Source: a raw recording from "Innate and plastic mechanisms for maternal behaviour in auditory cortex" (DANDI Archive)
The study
Mouse pups away from the nest emit ultrasonic distress calls, and virgin females can learn to retrieve them while co-housed with a mother and litter. The authors imaged calcium in excitatory or inhibitory auditory cortex neurons of female mice during tones, pup calls and altered calls, to ask how much call sensitivity is innate and how pup experience and oxytocin shape it.

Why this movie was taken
It is one of many recordings made to compare responses across sounds and animals. It shows the left auditory cortex, in vivo, of a pup-experienced (co-housed) virgin female, C57BL/6. Pitch-shifted versions of a pup call were played; the session name suggests call 71b (listed as a prototype) shifted by 3, 6 and 9 semitones (our reading). Sound times are not stored. One grey two-photon panel shows a calcium indicator (type not recorded) in excitatory neurons; brighter means higher calcium, which rises with firing. 230 frames at about 3.9 per second, 0 to 58.62 s, cut from raw frames 508-741 of 980. A 5-frame running mean (1.3 s) and 1.1 px smoothing blur brief events; fine flicker is photon noise. Contrast is fixed; motion and bleaching are uncorrected. Scale is not recorded; the picture may be rotated or mirrored. The excerpt may be uneventful.

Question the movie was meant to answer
Do excitatory neurons here change in brightness while pitch-shifted pup calls are played, and if so which cells, when and how strongly?

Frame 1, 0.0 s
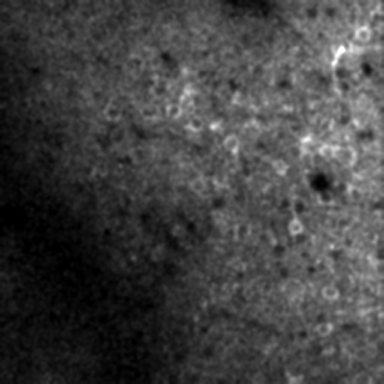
Excitatory neurons of the auditory cortex sit here in a mesh of their own dendrites and axons, and the calcium indicator they carry follows their firing. Spikes open voltage-gated calcium channels, calcium floods the cytoplasm within milliseconds, and pumps and buffers clear it more slowly, so a burst should appear as a cell body that brightens quickly and fades over about a second or more. Many somata are rings around dim centres because the indicator fills the cytoplasm but is largely kept out of the nucleus. The haze between them is neuropil, and the round dark gap among the brighter cells is probably a blood vessel in cross-section; smaller dark spots may be unlabelled cells or capillaries.

In this co-housed female, the recording asks whether these neurons respond to a pup call moved up or down in pitch, and so how tightly they are tuned to its natural frequency.

At the start, a few somata and one thick process stand out, including a cluster in the close-up, while most cells barely exceed the neuropil. One frame cannot separate recent firing from high resting calcium or strong indicator expression, so this serves as the baseline. The dark corner probably reflects poor light access or weak expression, not silent neurons.

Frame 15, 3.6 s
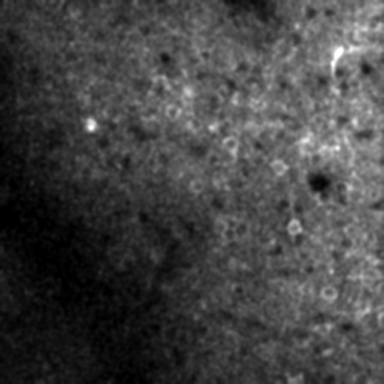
One excitatory neuron on the dimmer side of the field has just loaded with calcium, most likely from a burst of spikes. Nothing stands out there at the start and it is at most faint at 3.1 s, yet by 3.6 s its signal is roughly three times its resting level. Voltage-gated channels let calcium in faster than pumps can clear it; the running mean stretches the rise, so the true onset was probably sharper. It is a small filled spot rather than a ring, which fits a soma grazed above its nucleus.

No neighbouring soma brightens with it, so the spiking is sparse. The neuropil on the dimmer side and in the middle does rise by several percent at the same time, which suggests weak, distributed activity in axons and dendrites around this cell rather than one isolated burst.

The tissue also shifts slightly: a ring-shaped soma near the thick process fades and the process changes outline. Sideways movement is only a small fraction of a cell's width, and the surroundings at 0.3 s look much as they do now with the spot dark, so a change of focus alone explains the spot poorly. Without sound times, the burst could be evoked or spontaneous.

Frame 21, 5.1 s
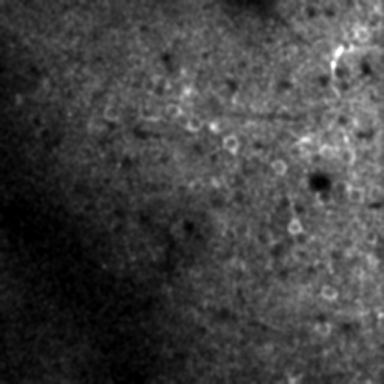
The excitatory neuron on the dimmer side is clearing its calcium, and the neuropil around it falls back with it. The soma peaks near 3.8 s at more than three times its resting level, holds to about 4.3 s, is down by half at 4.6 s and nearly gone by 5.1 s. The running mean accounts for most of that duration, so the burst was brief and its tail short. A short tail does not rule out calcium: in brain slices a five-spike transient reported by GCaMP6f, a fast indicator, halves in about 0.3 s (PMC5138832), though the indicator used here is not recorded.

The neuropil in the middle and on the dimmer side peaks with the soma, about 8% above its level before, and declines over the same second. Activity shared by one strongly driven cell and the processes around it fits this better than one cell crossing the focal plane.

The tissue also settles a little in depth, as several somata nearer the middle gain crisp rings, dark streaks that are probably capillaries come into view and a ring-shaped soma shows again near the thick process. Those sharper rings are therefore not evidence of firing.

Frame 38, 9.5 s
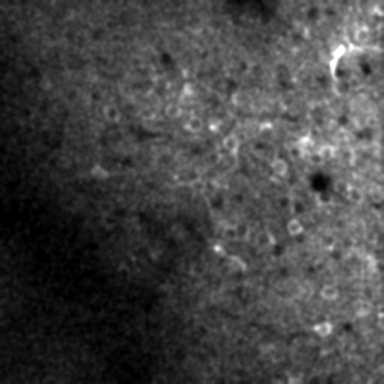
A small ensemble of excitatory neurons has begun to fire together after more than three quiet seconds. Within about half a second, calcium rises at several separate places: a bead with a short curved process at the edge of the dim region leads at 9.2 s, then a compact spot above the vessel, a soma with thin processes on the dimmer side and a soma low in the field follow by 9.5 s, while the thick process also brightens.

The cells are scattered, yet they rise almost together, as expected when connected or commonly driven neurons spike in a short window. The low soma was already faintly visible as a ring and now fills with signal in the same place. The neuropil on the brighter side is rising with them.

The tissue hardly moves sideways during these onsets, and around the bead the background looks the same as at 6.9 s, when the bead was dark. A depth shift is therefore an unlikely explanation for the whole group, although slight focus changes probably account for the dark capillary-like streak losing contrast and the pyramidal-looking soma losing part of its dendrite.

Most somata do not join in, so the activity is coordinated but sparse.

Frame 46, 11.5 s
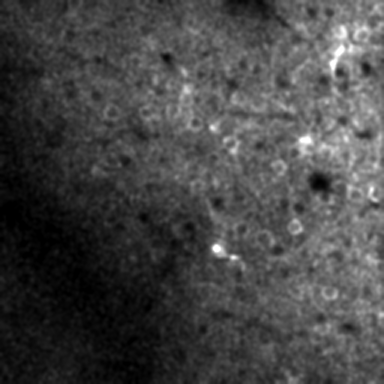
The ensemble's firing spreads as a cascade, with a first group of excitatory neurons peaking at about 10.0 to 10.5 s and others taking over afterward. The filled soma on the dimmer side reaches about two and a half times its resting signal, and the low soma, a soma above the vessel and another near the pyramidal-looking neuron rise beside it. The thick process brightens strongly over the same frames. By 11.3 s the dim-side and low somata have mostly cleared their calcium.

The bead and its process at the edge of the dim region dip at 10.5 s and then fire a second, larger burst, reaching about three times rest by 11.5 s. A partial ring beyond the vessel rises from 10.8 s, and a soma beside the thick process lights up at 11.5 s. These staggered times argue against one shift of the imaged plane, which would bring cells in and out together.

The tissue barely moves sideways, and the surroundings of these cells resemble earlier frames in which they were dark. Neuropil on the brighter side climbs by about 8%, in two steps that match the two groups. Recurrent excitation or a common input could drive such a sequence; without sound times neither can be tied to a call. Most somata stay steady.

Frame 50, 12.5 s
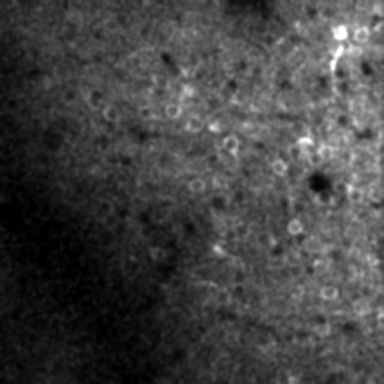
The cascade is dying out in one group of cells while a last excitatory neuron loads with calcium. The bead and its short process hold until about 11.8 s and then decline to under half their peak by 12.5 s, a graded fall that fits calcium being cleared after spiking stops. The partial ring beyond the vessel falls over the same second.

The soma beside the thick process does the opposite. It climbs steeply around 11.5 s and by 12.5 s is bright and filled, more than double its resting signal. A burst of spikes is the likely cause, since the background around it looks the same as at 6.9 s, when this soma was dark. Its rise as the others fall continues the staggered order of firing.

The capillary-like streak blurs and a new ring sharpens nearer the middle, so the plane still drifts a little, but sideways movement stays a tiny fraction of a cell's width. Several ring-shaped somata around the vessel stay steady, so the firing remains confined to a small ensemble.

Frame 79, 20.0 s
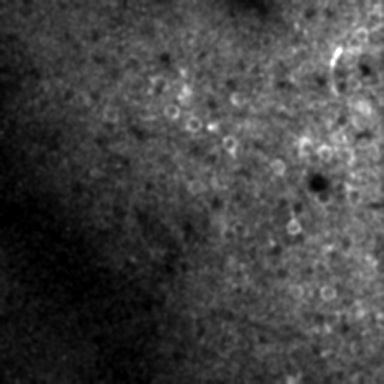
The excitatory neurons return to rest once the cascade ends, with no comparable burst over the next seven seconds. The soma beside the thick process clears its calcium quickly, falling from more than double its resting signal at 12.5 s to near rest by 13.3 s. Its disappearance does not require the cell to leave the plane, because at rest it was already too dim to stand out when the surroundings looked the same. The bead at the edge of the dim region fades through a longer tail that lasts to nearly 14 s.

The thick process stays visible throughout, so it probably has strong expression or high resting calcium beneath the extra rise it showed at 10 s.

Below the vessel, a probable pyramidal neuron shows its apical dendrite clearly from 13.8 to 16.4 s and only as a stub by 20.0 s, while its soma changes little. That fits a thin dendrite moving in and out of focus as the tissue wobbles slightly.

A hazy, soma-sized patch above the vessel brightens from about 19.5 s and is roughly a third above its earlier level by 20.0 s. A modest calcium rise in a cell just out of focus is possible; its decay is not yet visible.

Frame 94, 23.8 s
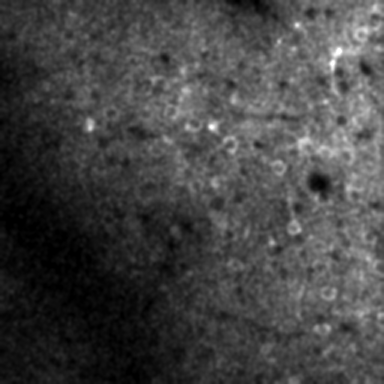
The same excitatory neuron that burst at 3.6 s is loading with calcium again, at exactly the same place on the dimmer side. It is dark at 23.0 s, passes half its rise at about 23.7 s and by 23.8 s outshines everything nearby. A repeat in one identified soma, with the same compact filled shape, favours spikes over a chance change of focus. The onset comes 20.4 s after the first, so a repeating sound is one possible trigger.

It does not act quite alone. A smaller filled spot nearer the middle begins to brighten with it, and small beads along a thin process beyond the thick one appear in the same step, while the neuropil in the middle and on the dimmer side starts to rise. Sideways movement is negligible over this step, although the thinning thick process suggests a slight change in depth.

Before this the cells were mostly quiet. The hazy patch above the vessel faded from 20.5 s to near rest by about 21.2 s, a pace compatible with calcium clearance, and the pyramidal neuron's dendrite, the capillary-like streak and one crescent-shaped ring changed with slow drift.

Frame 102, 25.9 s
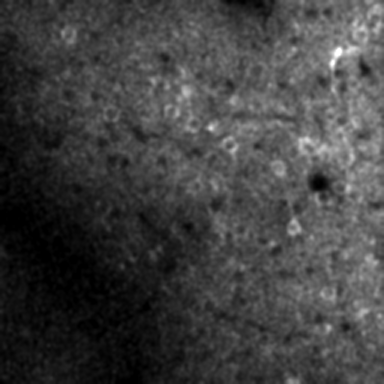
The repeating excitatory neuron on the dimmer side peaks and clears its calcium, and another neuron fires about a second behind it. The first soma reaches about three times its resting signal near 24.3 s, is down by half at 25.1 s and nearly gone by 25.6 s, almost the same time course as its first burst. The smaller filled spot nearer the middle and the beads along the thin process rise and fall with it.

Neuropil in the middle and on the dimmer side rises by more than a tenth at 24.3 s and then falls, the largest neuropil rise so far, while the brighter side gains only about 4 to 5%. Distributed input to this part of the cortex, together with strong spiking in a few cells, would produce such a local patch.

A soma farther out on the dimmer side then brightens as a ring from 24.6 s and more than doubles by 25.6 s before starting to dim. The ring shape fits indicator filling the cytoplasm around its nucleus, and the tissue moves very little sideways. Earlier frames that look alike in depth show this soma dark, so calcium entry is more likely than refocusing.

The pyramidal neuron's soma and several rings near the vessel hold steady: most somata still do not join in.

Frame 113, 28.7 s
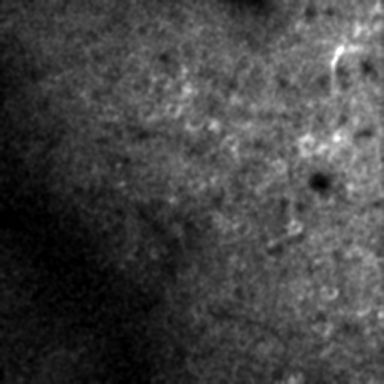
The ring-shaped excitatory neuron far out on the dimmer side clears its calcium, and then the tissue starts to move. That soma, still bright at 25.9 s, is near rest by 26.4 s, a quick but graded fall that fits the end of a short burst.

From about 27.9 s the whole field begins to slide sideways, abruptly after a slow drift, so new changes become hard to read. A compact spot above the vessel rises over the same frames and by 28.7 s is brighter than the ring-shaped soma beside it. A burst loading one soma or dendrite could do this, but a thin curved process next to it fades meanwhile, and the surroundings no longer closely match quieter frames, so the spot may simply have come into focus.

Other changes are structural. The capillary-like streak blurs, the ring nearer the middle breaks up, and the pyramidal neuron's apical dendrite reappears from about 27.1 s, joined by a probable basal dendrite by 28.7 s as its soma dims slightly. Firing would not erase a vessel's outline while revealing dendrites. No broad response is evident.

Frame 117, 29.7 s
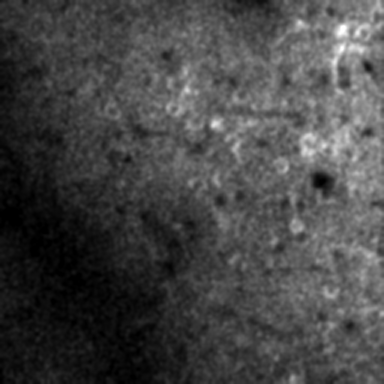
The cortex jumps to a new position, which makes most changes in this second unreliable as signs of firing. Between about 27.9 and 29.2 s the whole field slides sideways by roughly a quarter of a cell's width, and the cell outlines match their usual appearance far less well, so depth has probably changed too.

The spot above the vessel is brightest at 28.9 s and no longer distinct by 29.4 s, so it may be a cell crossing the plane; a brief burst remains possible. The capillary-like streak sharpens, a fainter one appears below the vessel, and the pyramidal neuron loses its basal dendrite while its soma turns from ring to filled disc, as if cut at a new level.

The filled soma beside the thick process is the better candidate for firing. It begins to rise at 28.9 s and more than doubles by 29.7 s, at the same place where it brightened at 12.5 s with little movement. A second burst in the same neuron is likely, although the jump could exaggerate it. The neuropil also rises across much of the field over the same second, perhaps because activity and body movement share a change in arousal.

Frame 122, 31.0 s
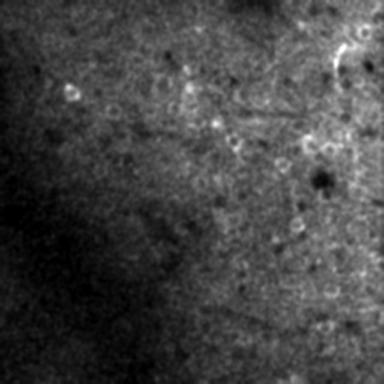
One excitatory neuron on the dimmer side has probably fired a burst. Nothing distinct marks it at 29.7 s; it is faint at 29.9 s, clear by 30.2 s and at nearly three times its resting signal by 31.0 s. It brightens as a ring, as expected when calcium fills cytoplasm around an indicator-free nucleus. It is a different cell from the one that burst at 3.6 and 23.8 s.

Its nearest ring-shaped neighbour changes little and the capillary-like streak stays visible through the onset. The whole field is still shifting by a small fraction of a cell's width, so a resting soma moving into focus cannot be excluded, and the decay will help.

The filled soma by the thick process dims gradually, to about half its peak by 30.5 s and a quarter by 31.0 s. This is slower than the abrupt loss expected from a jump of the plane, and fits calcium clearance in a neuron that has now brightened twice at the same place.

Movement continues elsewhere: the fainter streak below the vessel fades, a new ring emerges above the vessel, and the pyramidal soma returns from disc to ring. Few somata join in.

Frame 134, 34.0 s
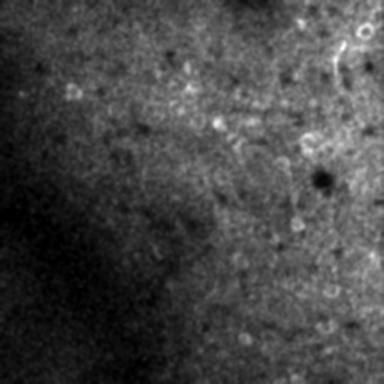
The excitatory neuron on the dimmer side has fired twice in close succession, the second burst much stronger than the first. Its soma falls by under half to 31.5 s, turns up before it has cleared, and peaks at about 32.8 s at more than four times its resting signal, the largest somatic rise so far. Calcium from the second burst therefore adds to what was left from the first.

The fall that follows is gradual: half the peak remains at about 33.8 s, and the ring is still visible at 34.0 s. This slow tail is what pumps and a releasing indicator produce, and it is too long to come from the running mean. A longer spike train probably explains why this tail outlasts those of the briefer bursts.

The plane keeps sliding, and at the peak the surroundings match quiet frames poorly, so movement may alter the measured size. It does not explain a ring that stays in place through two rises and a smooth decline. From 33.0 s the pyramidal neuron's apical dendrite reappears and a low ring emerges, while the ring nearer the middle breaks into a process. Without sound times the bursts cannot be tied to a call.

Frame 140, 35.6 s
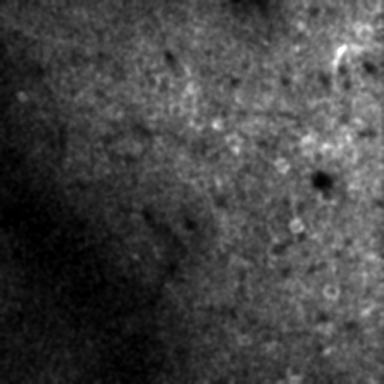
The excitatory neuron on the dimmer side goes on clearing its calcium while the cortex moves around it. Its signal falls smoothly, dropping by about half every half second, from still more than double its resting level at 34.0 s to almost nothing by 35.6 s. A decline this regular supports a real burst rather than a soma leaving focus, because it continues without a step while the field reaches its greatest sideways shift at about 34.3 s and then swings back.

Neuropil in the middle and on the dimmer side peaks near 34.6 s, over a tenth above its later level, and the brighter side rises as well. The peak comes about 10.3 s after the one at 24.3 s. Movement at the same moment makes its cause uncertain, and the soma that burst at 3.6 and 23.8 s shows at most a faint patch.

Other somata change outline rather than fill in. A small ring returns beside the fading neuron, the pyramidal soma gains a fuller ring as its apical dendrite shortens, and the broken ring nearer the middle closes again, while the ring beside the vessel blurs. These mixed gains and losses fit a new optical section.

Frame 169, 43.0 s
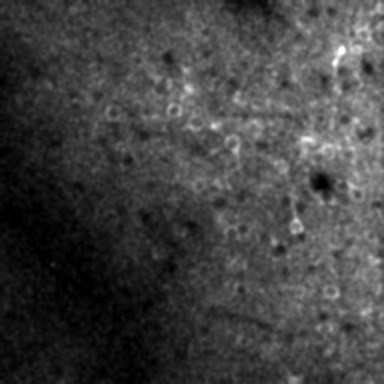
No excitatory soma fires a strong burst here, although the neuropil swells twice while slow drift carries cell bodies into the imaged plane. Neuropil in the middle and on the dimmer side rises by several percent at about 37.9 s and again, less, at 41.2 s, as if axons and dendrites were weakly active without driving the visible somata hard. Neither peak falls about 10 s after the one at 34.6 s, so these look spontaneous.

Three somata nearer the middle and toward the dimmer side emerge faintly from about 39.4 s and stand as crisp rings by 43.0 s. Their centres stay dark, so the plane now likely cuts through their nuclei. They gain outline over seconds as the field drifts back toward its earlier position, which favours movement over firing. A lower capillary-like streak sharpens alongside them.

The pyramidal neuron's apical dendrite also comes and goes, ending long and distinct at 43.0 s. The soma between this neuron and the vessel turns from ring to filled disc by 39.4 s, then fades by 43.0 s; a cut above or below the nucleus would look the same as a modest calcium rise. The thick process stays bright throughout.

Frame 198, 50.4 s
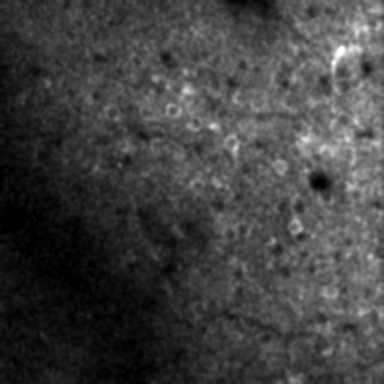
The excitatory somata remain mostly quiet, but the neuropil brightens again in step with an emerging rhythm. In the middle and on the dimmer side it peaks at 45.1 s, by close to a tenth, much more than on the brighter side. Similar peaks came at 3.8, 24.3 and 34.6 s, close to multiples of 10.2 s apart, so a sound repeated at that interval is a plausible guess. The soma that burst at 3.6 and 23.8 s stays dark this time, so it does not fire at every such moment. A smaller rise near 48.1 s falls outside the rhythm.

Most other changes look like slow drift in depth. The pyramidal neuron keeps its apical dendrite to about 46.6 s and has largely lost it by 50.4 s, while its soma stays ringed. The low ring blurs into a faint disc, and the ring beside the vessel is gone by the end.

The soma between the pyramidal neuron and the vessel repeats its switch between ring and filled disc, which favours a changing cut past its nucleus over calcium entry. The thick process stays bright and gains a curved branch by 50.4 s, probably existing dendrite coming into plane, since growth would be far slower.

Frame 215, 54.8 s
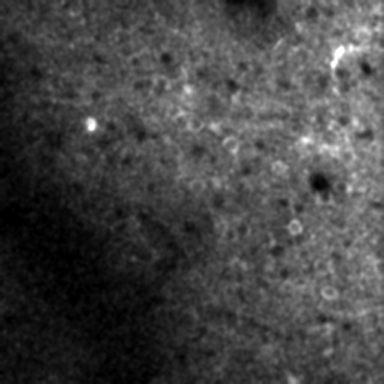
The repeating excitatory neuron on the dimmer side fires for a third time, in the same place and with the same compact, filled shape as at 3.6 and 23.8 s. It is dark at 54.0 s, passes half its rise at about 54.4 s and by 54.8 s is the brightest thing among its neighbours. This onset comes 30.7 s after the second, which came 20.4 s after the first; both gaps are multiples of about 10.2 s. That regularity suggests that a sound repeated on this interval drives the cell on some presentations, although sound times are not stored.

The companions from 23.8 s return as well. The smaller filled spot nearer the middle rises again, a short thin process lights up short of the thick one, and neuropil in the middle and on the dimmer side climbs. The same small set of cells joining twice points to a common input.

Two ring-shaped somata near the spot fade from 53.2 s and both capillary-like streaks weaken, so a slight depth change may accompany the burst, perhaps a small body movement. It does not explain the spot, because the surroundings closely resemble those at 45.8 s, when this soma was dark. Most other somata do not join in.

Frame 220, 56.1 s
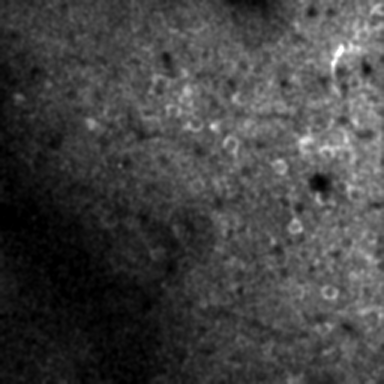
The repeating excitatory neuron reaches its strongest response and begins to clear its calcium. Its soma peaks at about 55.0 s at more than three and a half times its resting signal, is down by half near 55.9 s and is a faint patch by 56.1 s. The fall is slightly slower than after its first two bursts, which fits a larger calcium load.

The smaller filled spot nearer the middle peaks with it and has almost gone by 56.1 s, and the short thin process near the thick one fades. Neuropil in the middle and on the dimmer side peaks at 55.0 s, over a tenth above its level before, against about 5% on the brighter side, and then declines with the cell. As at 24.3 s, the activity is local: a few strongly active cells within a patch of weakly active processes.

Several somata nearer the middle regain crisp outlines around dark centres and a capillary-like streak sharpens, so focus changes a little, but sideways movement is negligible. The pyramidal neuron and the rings near the vessel do not change their signal with the burst, so most labelled cells stay out of it.

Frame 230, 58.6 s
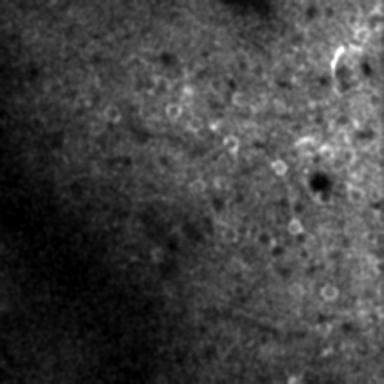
The excitatory neurons end the excerpt at rest, as the repeating neuron finishes clearing its calcium. Its remnant on the dimmer side is essentially gone by 56.6 s and the neuropil around it returns to its low level.

What changes remain look like slow drift of the imaged plane. Two nearby somata form clear rings by 57.9 s, and another ring appears by the thick process from 57.3 s; all gain outlines, as when a plane reaches their nuclei. The patch above the vessel thins to a crescent. The soma between vessel and pyramidal neuron brightens by only about a tenth as the pyramidal neuron's apical dendrite lengthens, so a new cut explains both.

Across the excerpt, firing is sparse but real. One neuron on the dimmer side burst at 3.8, 24.3 and 55.0 s, each time with a local neuropil rise; a separate ensemble fired in sequence from 9.2 to about 13 s; and another soma gave the largest rise, with a slow decay, at 32.8 s. The regular spacing of the first cell's bursts suggests a repeated sound, but missing sound times leave that a guess.

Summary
Excitatory auditory cortex neurons admit calcium when they spike, and their indicator brightens, then dims as calcium is cleared. Most somata appear as rings around nuclei that largely exclude the indicator, set in a haze of neuropil.

Over 58.6 s, a few neurons fired clear bursts while most stayed quiet. One soma on the dimmer side burst three times in the same place, peaking at 3.8, 24.3 and 55.0 s at three to four times its resting signal. A smaller spot nearer the middle joined it at 24.6 and 55.3 s, and the neuropil around them rose by about 8 to 13%. From 9.2 to about 13 s, several scattered cells and processes fired in sequence with almost no sideways movement. Another soma burst twice, rising more than fourfold at 32.8 s and then decaying by half about every half second.

Movement was real but limited. The field slid by about a quarter of a cell's width between 27.9 and 29.2 s and drifted until about 43 s, so changes in that stretch, such as the spot above the vessel at 28.9 s, are less certain. Slow depth drift explains most rings and dendrites that came and went.

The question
Yes, some excitatory neurons brighten, in a sparse pattern. The strongest are the repeating soma on the dimmer side (3.8, 24.3 and 55.0 s) and a different soma there at 32.8 s. Before and after the repeating soma's bursts, frames with matching surroundings show it dark, so focus alone does not explain it.

Sound times are missing, so no change can be assigned to a call. The repeating soma's onsets are, however, 20.4 and 30.7 s apart, multiples of about 10.2 s, and neuropil peaks at 34.6 and 45.1 s fall near the same spacing. In another mouse's pitch-shift recording, cell onsets cluster on the same 10.2 s cycle; two other pitch-shift recordings show no such clustering of cell onsets. The spacing may be the sound interval. If so, this soma answered three of six presentations, either because it prefers some pitch shifts or because it is unreliable, and the ensemble at 9 to 13 s and the bursts at 30 to 33 s fell off the cycle and may be spontaneous. Weak responses could still be hidden by averaging and movement.

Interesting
1. One soma fires on some beats of a 10.2 s cycle (3.8, 24.3, 55.0 s) but stays dark at 45.1 s, when the neuropil still rises. It may be tuned to some shifted calls while its inputs respond more broadly. Confidence is moderate for the rhythm and low for the tuning. Aligning its whole recording with the stimulus list would test both. Sparse responses are expected: in awake rat auditory cortex, sounds typically drive strong firing in under 5% of neurons at any instant (PMC2214813).

2. The cells active from 9.2 to 13 s took turns: first a bead at the edge of the dim region, then the dim-side and low somata, then the bead again, then the soma beside the thick process. Such a sequence may be spontaneous recurrent activity. I am fairly confident of the firing but not of its cause; checking whether the same order recurs, with body and pupil video, would help.

3. The soma beside the thick process brightened as a filled disc at 12.5 s and again at 29.9 s, and was hardly visible between. A filled nucleus is considered a sign of indicator side effects in other work (PMC9699699), but a cut off the nucleus looks the same, and a cell that returns to a dim rest responds normally. Confidence is low; a z-stack and a comparison of decay times with neighbours would test it.

